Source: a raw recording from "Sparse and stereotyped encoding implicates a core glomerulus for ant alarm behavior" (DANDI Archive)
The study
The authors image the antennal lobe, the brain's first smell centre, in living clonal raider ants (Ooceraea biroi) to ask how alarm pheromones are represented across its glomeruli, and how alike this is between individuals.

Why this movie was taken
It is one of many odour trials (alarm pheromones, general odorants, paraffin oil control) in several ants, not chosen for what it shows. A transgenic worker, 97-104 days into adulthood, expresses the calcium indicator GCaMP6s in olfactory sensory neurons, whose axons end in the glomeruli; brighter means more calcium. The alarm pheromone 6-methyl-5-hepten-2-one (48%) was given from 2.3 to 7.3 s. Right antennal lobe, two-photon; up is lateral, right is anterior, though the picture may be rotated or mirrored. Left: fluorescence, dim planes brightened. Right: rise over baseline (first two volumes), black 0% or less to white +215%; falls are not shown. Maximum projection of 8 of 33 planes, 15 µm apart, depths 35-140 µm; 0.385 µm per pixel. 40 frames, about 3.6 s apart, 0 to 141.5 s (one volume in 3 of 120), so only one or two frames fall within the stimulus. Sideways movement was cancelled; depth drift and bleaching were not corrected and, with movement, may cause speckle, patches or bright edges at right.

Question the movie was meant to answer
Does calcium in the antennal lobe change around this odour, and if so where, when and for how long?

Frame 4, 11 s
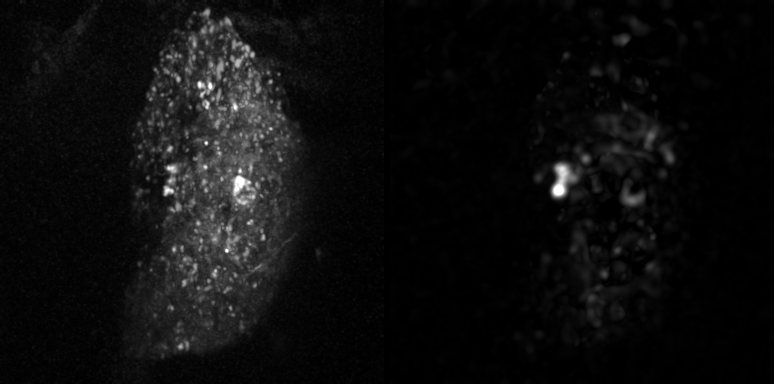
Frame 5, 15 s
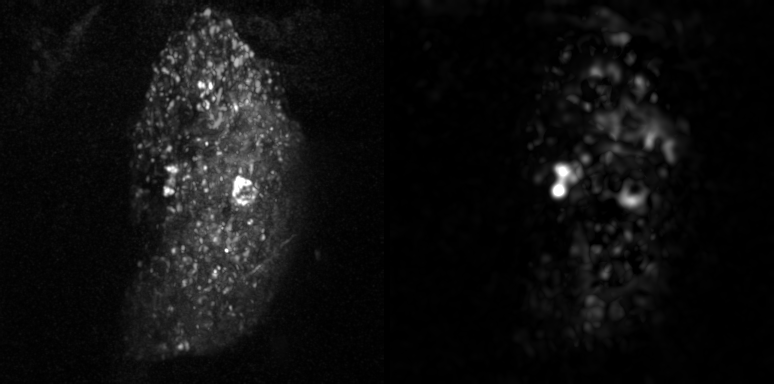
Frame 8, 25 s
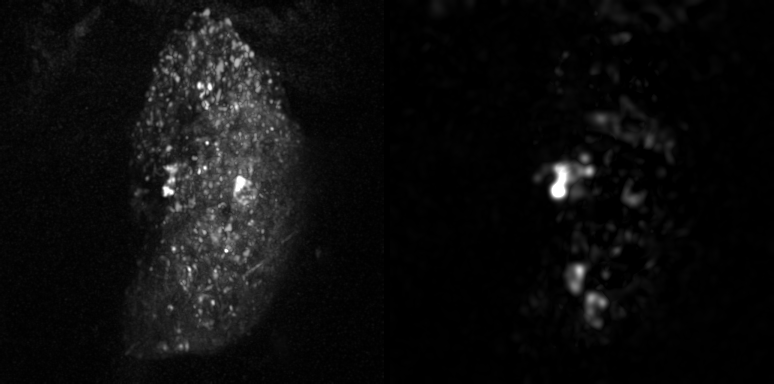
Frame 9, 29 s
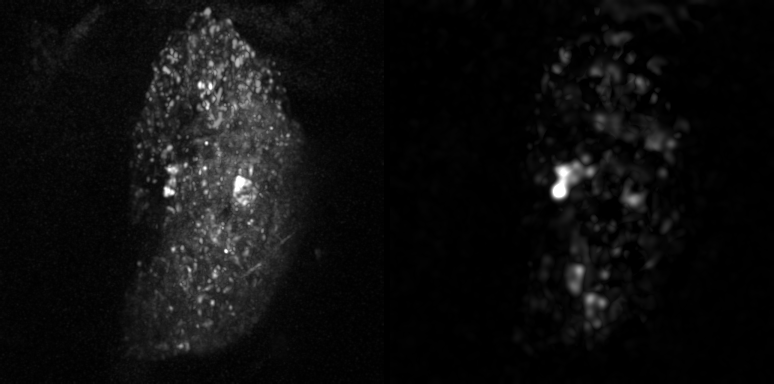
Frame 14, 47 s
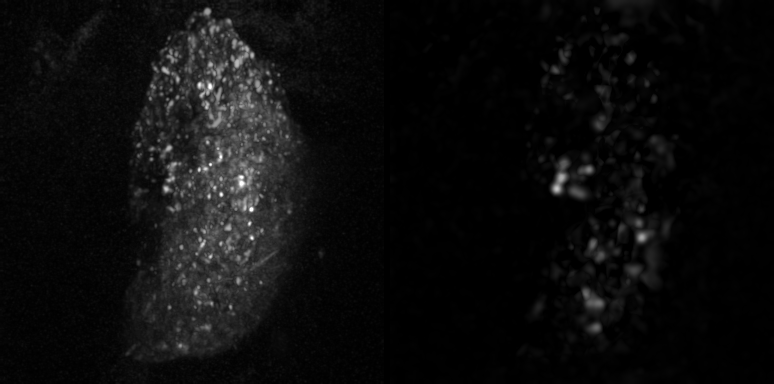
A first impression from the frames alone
Sensory-terminal calcium keeps building about 15 s after a 5 s alarm-pheromone pulse and takes about 70 s to clear. Seen: two joined spots rise in a fixed place by about 7 s, grow until about 22-25 s, stay high to 44 s, are still raised at 62-65 s and are nearly gone by 80 s at similar depth. Known: GCaMP6s decay lasts seconds at most and cannot raise a signal. Inference: the receptor neurons keep firing, from lingering ketone, slow receptor shut-off, or sustained presynaptic calcium entry. For an alarm signal this could act as a peripheral memory that outlasts the cue. The notes report that a second trial also stays bright. A carried-over response could also explain why the site starts bright in the paraffin oil trial.

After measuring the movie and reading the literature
Ant alarm-scent signal long outlasts its brief puff
In one living ant, two neighbouring spots in the brain's first smell centre brightened for about 15 to 20 seconds around a 5-second puff of alarm scent and, in the one recording long enough to show it, took more than a minute to fade, but whether nerve cells or leftover scent kept the signal going was not tested.

The test that would decide the cause, odour measured at the antenna together with receptor firing, cannot be run on these files, and the timing test came out against part of the claim. What remains is a real but mechanistically open signal in one ant.

The ant received a 5 s pulse of the alarm ketone 6-methyl-5-hepten-2-one while calcium was imaged in its smell-neuron terminals. Two joined spots at the posterior edge of the lobe rose four- to sixfold, peaked at 22-25 s, halved by 47 s and reached 10% by 83-87 s. Nothing else in the lobe changed as much, and the surroundings stayed steady. Frame 1 lies at another depth and drift continues, so size and decay rate are uncertain; but in frames of matching texture the spots still rise in 15-16 of 16 pairs and fall in over 90% of 250, and the fall survives regression on texture.

The rise repeated in the second ketone trial (2 of 2 trials), not with paraffin (0 of 1), where the spots began bright, stepped up slightly with a depth shift and then faded. The repeat's late fall coincides with a depth shift and cannot be counted. Full clearing rests on one recording. In three other ants, slow rises appeared at other sites (3 of 3, one weak); a posterior site in one of them brightened only in the computed panel, not in raw fluorescence.

In four of five ketone movies the rise starts only after the nominal end of the pulse, and the lab's later Methods mention a valve delay. So 'fifteen seconds after the pulse' is not secure; a signal that builds for 10-20 s from onset and far outlasts 5 s is.

Excerpting matters: one volume in three and 8 of 33 planes are shown as a maximum projection. It could distort amplitude and timing by a few seconds; it is unlikely to create the whole course, given the depth-matched result and the repeat of the rise.

Lingering ketone is my first explanation: strong dose, parafilm beside the antennae, variable onset. Persistent receptor-neuron activity is the main rival, with shorter fly precedents; lasting presynaptic calcium is a third. Peripheral memory is untested, and carry-over into the paraffin trial is possible but trial order is unknown.

The source paper could not be opened. The nearest paper that I opened, PMC11265976, handles responses to 47 s; only the minute-long clearing of one ketone response is left as new.

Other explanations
1. Persistent receptor-neuron response (slow shut-off or slow odour removal in the sensillum): about 30%. For: strong pulses give post-pulse firing in fly receptor neurons; loss of odorant-binding proteins prolongs responses. Against: nothing here separates it from lingering odour.
2. Presynaptic calcium lasting without firing: about 10%. For: fly terminal calcium stays sustained while firing adapts. Against: that odour was still present.
3. Depth drift, movement or projection as the sole cause: about 5%. Drift is real and distorts size and decay rate; rises and falls between texture-matched frames argue against it. Only 8 of 33 planes, 15 um apart, are shown, so part of a small glomerulus could slip between planes; a full 33-plane trace is needed to exclude this.
4. Indicator kinetics alone: under 3% (established knowledge: seconds).
The causes in the first explanation and rivals 1-2 can act together.
Carry-over as the reason for the bright paraffin start is a separate question: plausible, about 55%. For: same place and a similar fall (tau 21-25 s with fixed floor). Against: free fit unconstrained (50 +/- 19, 57 +/- 31 s); trial order unknown; residue or spontaneous activity fit too.
Peripheral alarm memory: untested.

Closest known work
Nearest: PMC11265976 (opened, main text and Methods passages): same lab, method, pulse and species; time courses to other alarm pheromones, and a slower decline of 3-hexanone responses in one glomerulus of old ants. Left as new: only the 142 s view of one ketone response clearing over about 70-80 s, in one ant.
PMC5960692 (opened, passages): fly receptor-axon calcium outlasts a 10 s odour, but after-responses there do not predict odour identity, which counts against a simple peripheral memory.
PMC4994068 (opened, passages): strong 1 s pulses give sustained post-pulse activity in fly receptor neurons; measured mainly seconds after offset, and sharpened at the terminals.
PMC6581506 (opened, passages): fly terminal calcium sustained during 2 min of continuing odour.
PMC2841603 (opened, passages): carpenter ant projection neurons may peak after a 1 s odour and return over several seconds; other cell type, shorter.
PMC9028461 (opened, passages): review; loss of odorant-binding proteins or an esterase prolongs responses.
PMC9941220 (opened, passages): alarm behaviour of this species; no neural timing.
PMC13733831 was opened but held only a short text with no match. 'Supersustained' fly odour responses are a memory lead, not found by search.

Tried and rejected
Depth drift as sole cause: texture-matched pairs and texture regression argue against it for this movie; for the repeat's fall they do not settle it. Bleaching or gain (ring stable). Chance bright box. dF/F amplitude from the right panel (frame 1 at another depth; clipping; panel brightens at Spot B in paraffin and at a posterior site in another ant with flat or falling raw signal). The bright anterior site as an internal comparison (it changes with depth in frames 1 and 14). Free exponential fit to the paraffin fall (unconstrained). First plotting script failed and was replaced.

